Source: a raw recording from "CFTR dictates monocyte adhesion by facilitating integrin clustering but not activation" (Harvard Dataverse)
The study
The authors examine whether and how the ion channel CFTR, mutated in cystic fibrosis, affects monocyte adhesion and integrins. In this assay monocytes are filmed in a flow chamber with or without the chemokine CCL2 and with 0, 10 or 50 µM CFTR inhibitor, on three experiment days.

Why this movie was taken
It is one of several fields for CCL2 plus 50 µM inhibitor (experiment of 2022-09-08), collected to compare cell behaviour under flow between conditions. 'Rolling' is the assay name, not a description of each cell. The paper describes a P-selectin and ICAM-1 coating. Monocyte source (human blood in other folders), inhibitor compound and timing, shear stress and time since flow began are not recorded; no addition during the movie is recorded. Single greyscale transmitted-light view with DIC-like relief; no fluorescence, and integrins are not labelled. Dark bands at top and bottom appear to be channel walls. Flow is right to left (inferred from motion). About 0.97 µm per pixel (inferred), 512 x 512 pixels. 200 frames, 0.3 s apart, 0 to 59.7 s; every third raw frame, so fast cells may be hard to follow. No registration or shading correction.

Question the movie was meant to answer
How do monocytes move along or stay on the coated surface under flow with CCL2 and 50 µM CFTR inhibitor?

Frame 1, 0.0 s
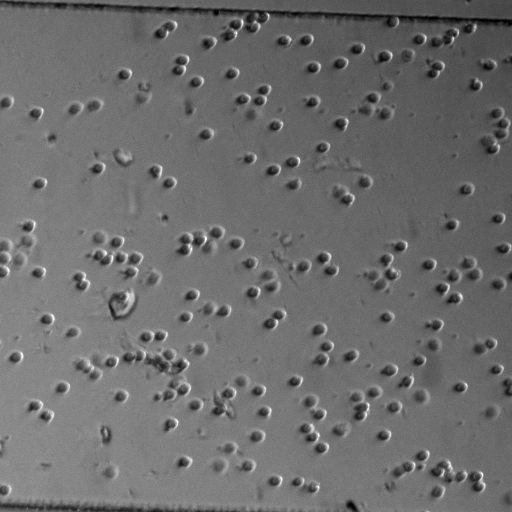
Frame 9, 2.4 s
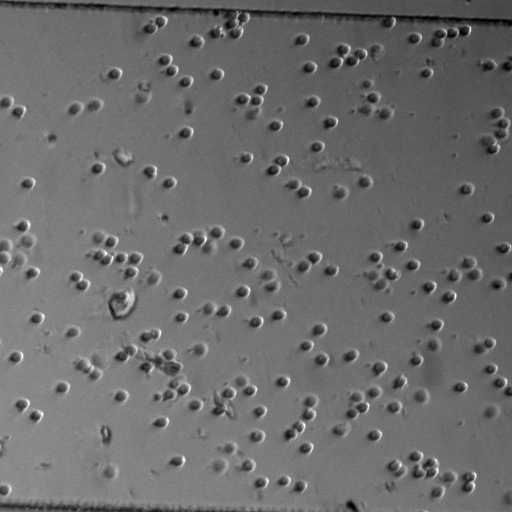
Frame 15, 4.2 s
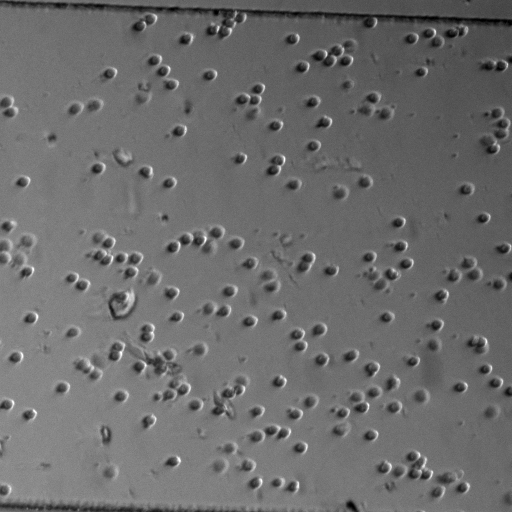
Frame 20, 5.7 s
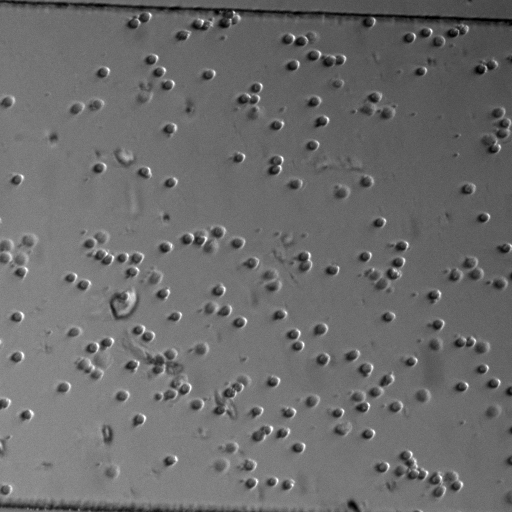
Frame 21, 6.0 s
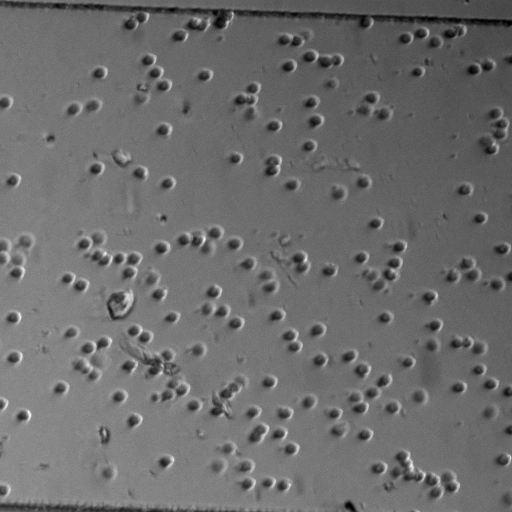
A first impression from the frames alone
One monocyte rolls at a nearly constant 1.4 µm/s for over 45 s without arresting, as neighbours keep quite different speeds. Seen (positions estimated from the contact sheets): this cell advances in small, even steps, about 65 µm between 0 and 45.9 s, with no clear hop or stop. It slides around a holder, then advances somewhat faster beyond it. Another roller a few diameters away keeps about 2–3 µm/s for nearly 40 s, and one nearer the lower wall keeps about 4–6 µm/s. In one narrow lane above midfield, the roughly 15 µm/s outlier and a cell at about 2.7 µm/s cross at similar heights. Each cell's own speed thus seems to persist more than the notes' bond-by-bond hopping account suggests. Inference: speed may be set by the cell (PSGL-1 number, microvilli, partial integrin extension) rather than by local coating. Established: in other leukocytes, intermediate-affinity LFA-1 on ICAM-1 slows selectin rolling without arresting the cell. A cell held in that state for most of a minute, despite CCL2, would fit activation without effective clustering, but a selectin-only slow roller would look the same.

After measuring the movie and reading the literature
Each rolling monocyte tends to keep its speed
In this movie 51 of 59 white blood cells rolling along a coated surface stayed on the same side (faster or slower) of the group's middle speed throughout tracking, and equally slow, steady rollers appeared without chemokine or drug, so this looks like ordinary differences between cells; the cause was not tested.

What could not be tested comes first: no integrin or selectin block, ligand label or raw-rate frames were available, so the cause of a cell's speed is not shown.

The first reader saw one monocyte creeping at about 1.4 um/s for over 45 s beside faster neighbours. That is real. Two tracks fit; they advance 66 and 67 um in 45.9 s with no stop longer than about a second and no identity swap. They are not unusually smooth: 6-s speeds range from 0.9 to 1.9 um/s. Neighbours roll at 1.5 to 7.6 um/s.

Speed persists within cells. In this movie 51 of 59 rollers stay on the same side of the median in both halves of their track, and 74% of the variance of 6-s speed lies between cells, against about zero for simulated identical cells. Where two cells cross the same patch, the one faster elsewhere is faster there in 22 of 24 distinct pairs. Here, then, speed follows the cell more than the floor.

The wider claim is weaker. Persistence recurs in all five other movies (ICC 0.39-0.68), but shared-patch order holds in 154 of 230 pairs overall, is not significant in C50_f2 (24 of 43) or CCL2_f2 (8 of 11), and is reversed in CCL2_f4 (1 of 6). Over 2.1 s most variation is within cells. One movie shows side-wall slowing.

Processing matters. Every third frame hides bond-level steps, so 'bond-by-bond hopping' is not refuted; 6-s averaging raises the between-cell share; keeping long tracks raises it too (0.78 in tracks lost inside the field, 0.65 in the rest).

Rolling also slows about every 30 um in 30 of 41 cells, and cell texture recurs at that distance, as turning cells with uneven stickiness would do. It is clear here and in vehicle, mixed or absent elsewhere, and shorter than the apparent cell diameter predicts.

The integrin reading earns little. Slow steady rollers are 22 of 78 long-tracked movers without CCL2 or inhibitor and 7 of 30 here, so neither chemokine nor failed clustering is needed; a minor integrin share is not excluded.

Nearest in print is patchy, once-per-turn adhesion in HL-60 cells on P-selectin (PMC5349612); heterogeneous rolling under identical conditions is stated in PMC1839892. Only the numbers are added. The source paper could not be opened; its record does not mention this. All movies come from one day, and monocyte source and shear are unrecorded. A sound, ordinary observation.

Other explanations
1. Partial LFA-1 engagement holds this cell (activation without clustering): about 8%. For: ICAM-1 in the described coating; LFA-1-mediated slow rolling is known in neutrophils. Against: movers tracked >=30 s, below 2 um/s and never below 0.2 um/s over 1.5 s number 22 of 78 in vehicle, 7 of 30 here, 7 of 53 (C50_f2), 5 of 36 (C50_f4), 3 of 21 and 6 of 21 (CCL2 alone). A chemokine-independent integrin share is not excluded; the blocking test cannot be run.

2. Local coating, lane or side wall: about 12% as the main cause. Same-patch covariance is inside its null in all six movies, but those nulls are wide, so modest patch effects remain possible. NA_f3 shows slowing near side walls (rho 0.31, p=1e-5; main movie -0.12, p=0.35), and CCL2_f4 a lane correlation of 0.20.

3. Common-mode flow or pump: disfavoured; distant cells at the same time correlate -0.011.

4. Tracking or sampling artefact: about 4% for the whole effect. Long-track selection inflates ICC (0.78 in tracks lost inside the field v 0.65 in others); the linker does not create it.

5. Cell size: rho 0.23, p=0.09, crude threshold diameter; not excluded as a contributor.

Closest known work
Nearest: PMC5349612 (opened), Li, Ha and Chemla 2017. HL-60 cells on P-selectin have patchy adhesion and dwell time repeats each rotation (30 cells). Same: a cell-surface property governs rolling fluctuations and repeats once per turn. Differs: cell line, no ICAM-1/CCL2; concerns variation within a turn, not persistent mean-speed differences between cells; translation-only tracking showed no period there, but does here when pooled in some movies.

PMC1839892 (opened): states that individual cells under identical conditions can behave quite differently and that rolling is jerky with fluctuating velocity. No variance partition in the passages read.

PMC8280113 (opened): ligand clustering, tethers and slings give slow, stable rolling on E-selectin in a leukaemic line.

PMC5098908 (opened): LFA-1-dependent neutrophil slow rolling, the rival mechanism.

PMC5663538 (opened): adhesion persistence by cell type, population level.

Left as new: only the numbers, i.e. a within/between-cell partition and a shared-patch comparison in these monocyte recordings.

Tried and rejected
Identity swap (strips) and linker bias (gates and simulation): rejected. Long-track selection: contributes but does not explain it (ICC 0.65 in tracks not lost inside the field). Floor patch, lane, wall, common mode: rejected as main cause in this movie only. 15 um/s outlier: not reproduced, maximum 11.4 um/s.

One-turn recurrence as a general claim: rejected. Slowness at 28-32 um exceeds its flanks in 30 of 41 (main, p=0.002), 71 of 91 (NA_f3, p=4e-8), 11 of 14 (CCL2_f2, p=0.03), 25 of 40 (C50_f2, p=0.08), 20 of 34 (C50_f4, p=0.2) and 10 of 21 cells (CCL2_f4, p=0.67). The averaged-curve peak exceeds its null clearly only in main, C50_f2 and NA_f3, barely in C50_f4, and not in CCL2_f2 or CCL2_f4. Texture was examined in three movies only, where the recurrence is weak (correlation 0.06-0.08; 67-80% of cells).

The measured apparent diameter, 13.8 um, would predict a turn of about 43 um, not 30; DIC relief probably inflates it, but this mismatch is against the rotation reading. No drug or CCL2 effect on speed is claimed. One script failed on a syntax error.

